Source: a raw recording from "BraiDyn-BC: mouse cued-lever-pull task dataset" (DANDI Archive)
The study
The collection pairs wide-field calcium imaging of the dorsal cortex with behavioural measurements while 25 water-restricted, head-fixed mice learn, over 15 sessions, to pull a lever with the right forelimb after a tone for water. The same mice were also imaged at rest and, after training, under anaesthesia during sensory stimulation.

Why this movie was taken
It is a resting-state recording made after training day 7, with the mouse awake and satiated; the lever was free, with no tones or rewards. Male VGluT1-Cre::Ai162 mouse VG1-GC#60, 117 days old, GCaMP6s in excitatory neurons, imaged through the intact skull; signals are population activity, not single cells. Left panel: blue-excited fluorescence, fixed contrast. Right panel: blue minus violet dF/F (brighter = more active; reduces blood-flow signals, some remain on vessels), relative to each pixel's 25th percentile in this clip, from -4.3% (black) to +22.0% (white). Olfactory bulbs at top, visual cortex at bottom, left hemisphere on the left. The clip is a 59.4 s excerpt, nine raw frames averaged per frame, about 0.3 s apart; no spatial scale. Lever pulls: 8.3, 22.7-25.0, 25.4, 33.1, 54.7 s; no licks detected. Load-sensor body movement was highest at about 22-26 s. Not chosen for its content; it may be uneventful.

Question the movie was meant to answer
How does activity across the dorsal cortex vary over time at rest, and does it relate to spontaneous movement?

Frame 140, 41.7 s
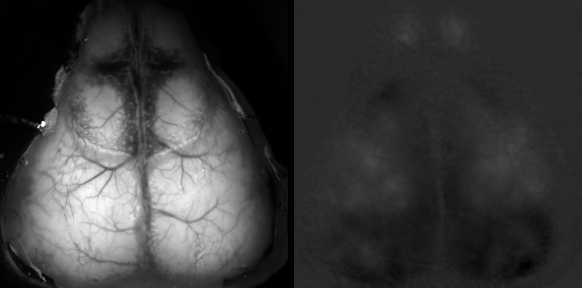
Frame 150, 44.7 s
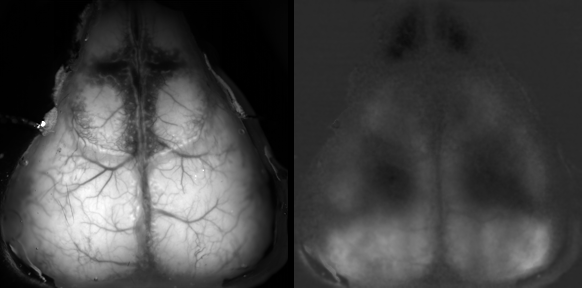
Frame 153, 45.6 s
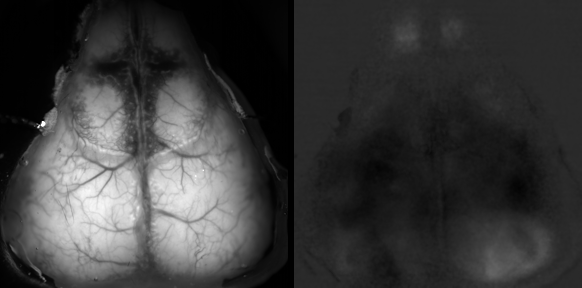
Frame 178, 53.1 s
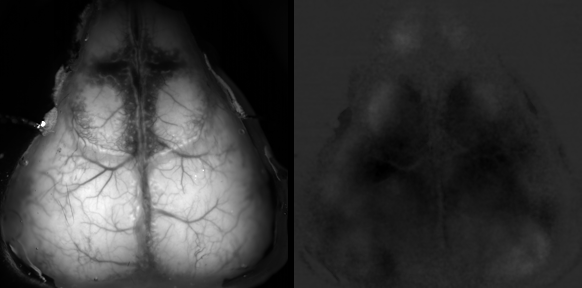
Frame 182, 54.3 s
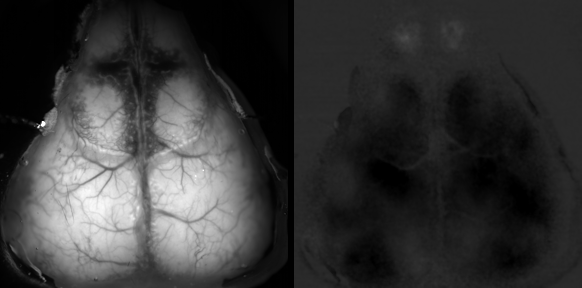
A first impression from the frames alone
Brief, nearly simultaneous bilateral visual bursts appear only in the later part of the clip, while the body is still. Seen: both sides switch on within about one or two averaged frames at 38.7, 44.7, 46.8, 52.2 and 53.4 s, usually falling within about 0.3-0.9 s. No comparable paired burst stands out earlier; the visual rise at 5.7 s was mainly left. At 44.7 s the active territory stops at a straight border with parietal cortex. Notes report similar size before blood-flow correction. Inference: blinks or eye movements changing the light seen by both eyes, spontaneous thalamocortical bursts, or a late drop in arousal could produce them. Synchronous events have also been reported in some GCaMP6 lines; the regional restriction and modest size argue against a generalised epileptiform event but do not exclude a focal one.

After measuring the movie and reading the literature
Brief paired visual-cortex bursts in a still mouse
In one mouse, the left and right visual areas briefly lit up together 19 times across three one-minute clips, 18 of them while its body moved less than usual; what triggers this is untested, and it is not confined to the late part of the recording.

The tests that would settle the cause, eye and pupil video, electrical recording and unaveraged frames, could not be run here. What follows is a description with an inferred explanation.

A mouse sitting in the dark can still switch on its visual cortex. In this clip both visual cortices brightened together at 38.7, 44.7, 46.8, 52.2 and 53.4 s, by about 5-9 % dF/F, peaking in the same 0.3 s frame in five of five, while somatosensory cortex stayed flat or dimmed. Sliding one hemisphere in time against the other yields about 0.5 such coincidences and never more than two, and the five events survive every choice of region tried. They are regional, present in the blue signal before correction, and not explained by motion. Averaging could not create them, but it hides any lag below 0.3 s.

The first reading needs three corrections. Three of five events are lateral visual patches and two also involve medial posterior cortex; the anterior border is a gradient. And 'late only' fails: a lower threshold or a small shift of the regions adds earlier events, and none of five other clips shows late-only events. A one-minute excerpt dominated early by movement-linked activity can make five events look like a late onset.

The boldest claim kept concerns one mouse. In three of three clips it shows paired bursts above chance, 19 in all, and 18 of the 19 fall in bins with less movement than that clip's median; 13 of 14 in the two clips that did not suggest the idea. Without the filter that itself favours stillness the link weakens but remains there (p 0.013). Against generalising: in the main clip alone it is marginal, it is largely absent in two other resting mice, and the bursts themselves are not robustly above chance in the three other mice. A drop below starting level followed only 9 of 19 events, which weakens a burst-then-silence account.

I commit to spontaneous synchronised visual-cortex transients of quiet wakefulness, about 55 %. Non-visual eye-movement signals are the main rival, about 25 %: saccades drive mouse V1 with the eyes silenced, at a comparable rate. Stray light is less likely given darkness and shielding, and epileptiform events less likely still.

The source passages read do not report these bursts. The nearest known result is bilateral ongoing cortical activity (PMC6510533); what is left as new is a small description in one mouse. The dataset's eye videos are the obvious next test.

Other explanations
Eye movements or eyelid closure acting through non-visual signals, about 25 %, untested. For: saccades drive mouse V1 with both eyes silenced by TTX, and head-fixed mice make 3.1 +/- 0.9 per minute, near 5-9 events per minute here. Open: size and bilateral spread at this scale.
Change of light at the eyes, about 12 %, untested. Against: darkness, blackened gaps, light shield, 850/910 nm camera lights. Residual excitation reaching the retina is not excluded.
Focal epileptiform events, about 5 %; needs field potential. For: such events in GCaMP6 lines are brief and bilateral. Against: usually anterolateral, infrequent or small in visual cortex, stereotyped; here extent varies and size is below ordinary visual activity in the same clip, up to about 17 %. An Emx1-Cre x Ai162 cross showed none; this VGluT1-Cre cross is not covered in the passages read.
Artefact, about 3 %. Against: regional map, displacement <=0.04 px, flat background, no saturation in visual regions, no duplicates, violet not mirroring the rise.
Late arousal drop specific to this clip: not supported; 0 of 5 other clips show late-only events.

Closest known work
Nearest: PMC6510533 (opened by keyword): ongoing activity in mouse cortex is largely bilateral in wide-field voltage and calcium imaging. Same: mirrored ongoing activity that includes visual areas. Differs: fluctuations across all areas, least bilateral in monocular V1; no discrete visual bursts in passages read. Left as new: only the description of brief, paired, visual-restricted events in one VGluT1-Cre::Ai162 mouse and their tendency to fall at still moments.
PMC12894671 (opened): spontaneous 5-Hz V1 bouts, median 0.54 s, about 0.03 per s; each evoked cycle is depolarisation then hyperpolarisation, and evoked bouts are shared with retrosplenial cortex. Similar duration and areas; differs in voltage imaging, blank screen, right hemisphere; 5 Hz cannot be seen in 0.3 s frames.
PMC5328594 (opened): spontaneous mesoscale motifs, thalamic neurons linked to unilateral and bilateral maps; no such burst in passages read.
PMC9534749, PMC10506534 (opened): saccade responses in visual cortex; candidate mechanism, cells not bilateral maps.
PMC5604087 (opened): epileptiform GCaMP6 events; usual site and prominence differ.
PMC9722264 (opened): slow-wave versus persistent activity, including mention of awake resting slow-wave-like activity; global propagation differs.

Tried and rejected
Late-only emergence: 0 of 5 other clips, and region- and threshold-dependent here. Motion, flicker, saturation, duplicates, blood-flow correction: rejected.
Could processing have made it? Nine-frame averaging and violet subtraction cannot create a paired regional rise also present in blue, but averaging hides any lag below 0.3 s, true width and any 5-Hz structure. The per-pixel 25th-percentile baseline makes absolute level and undershoot depth relative to this clip, and black clipping (1.7 % of left visual values) truncates it. The 59.4 s excerpt of a 10 min recording can make five events look like a late onset. Left panel is 8-bit, so violet is approximate.
Burst-then-suppression as a rule: rejected, 9 of 19. Olfactory-bulb coupling: inconsistent. Stillness: kept for mouse 60 only. Fast decay versus GCaMP6s kinetics: not tested.

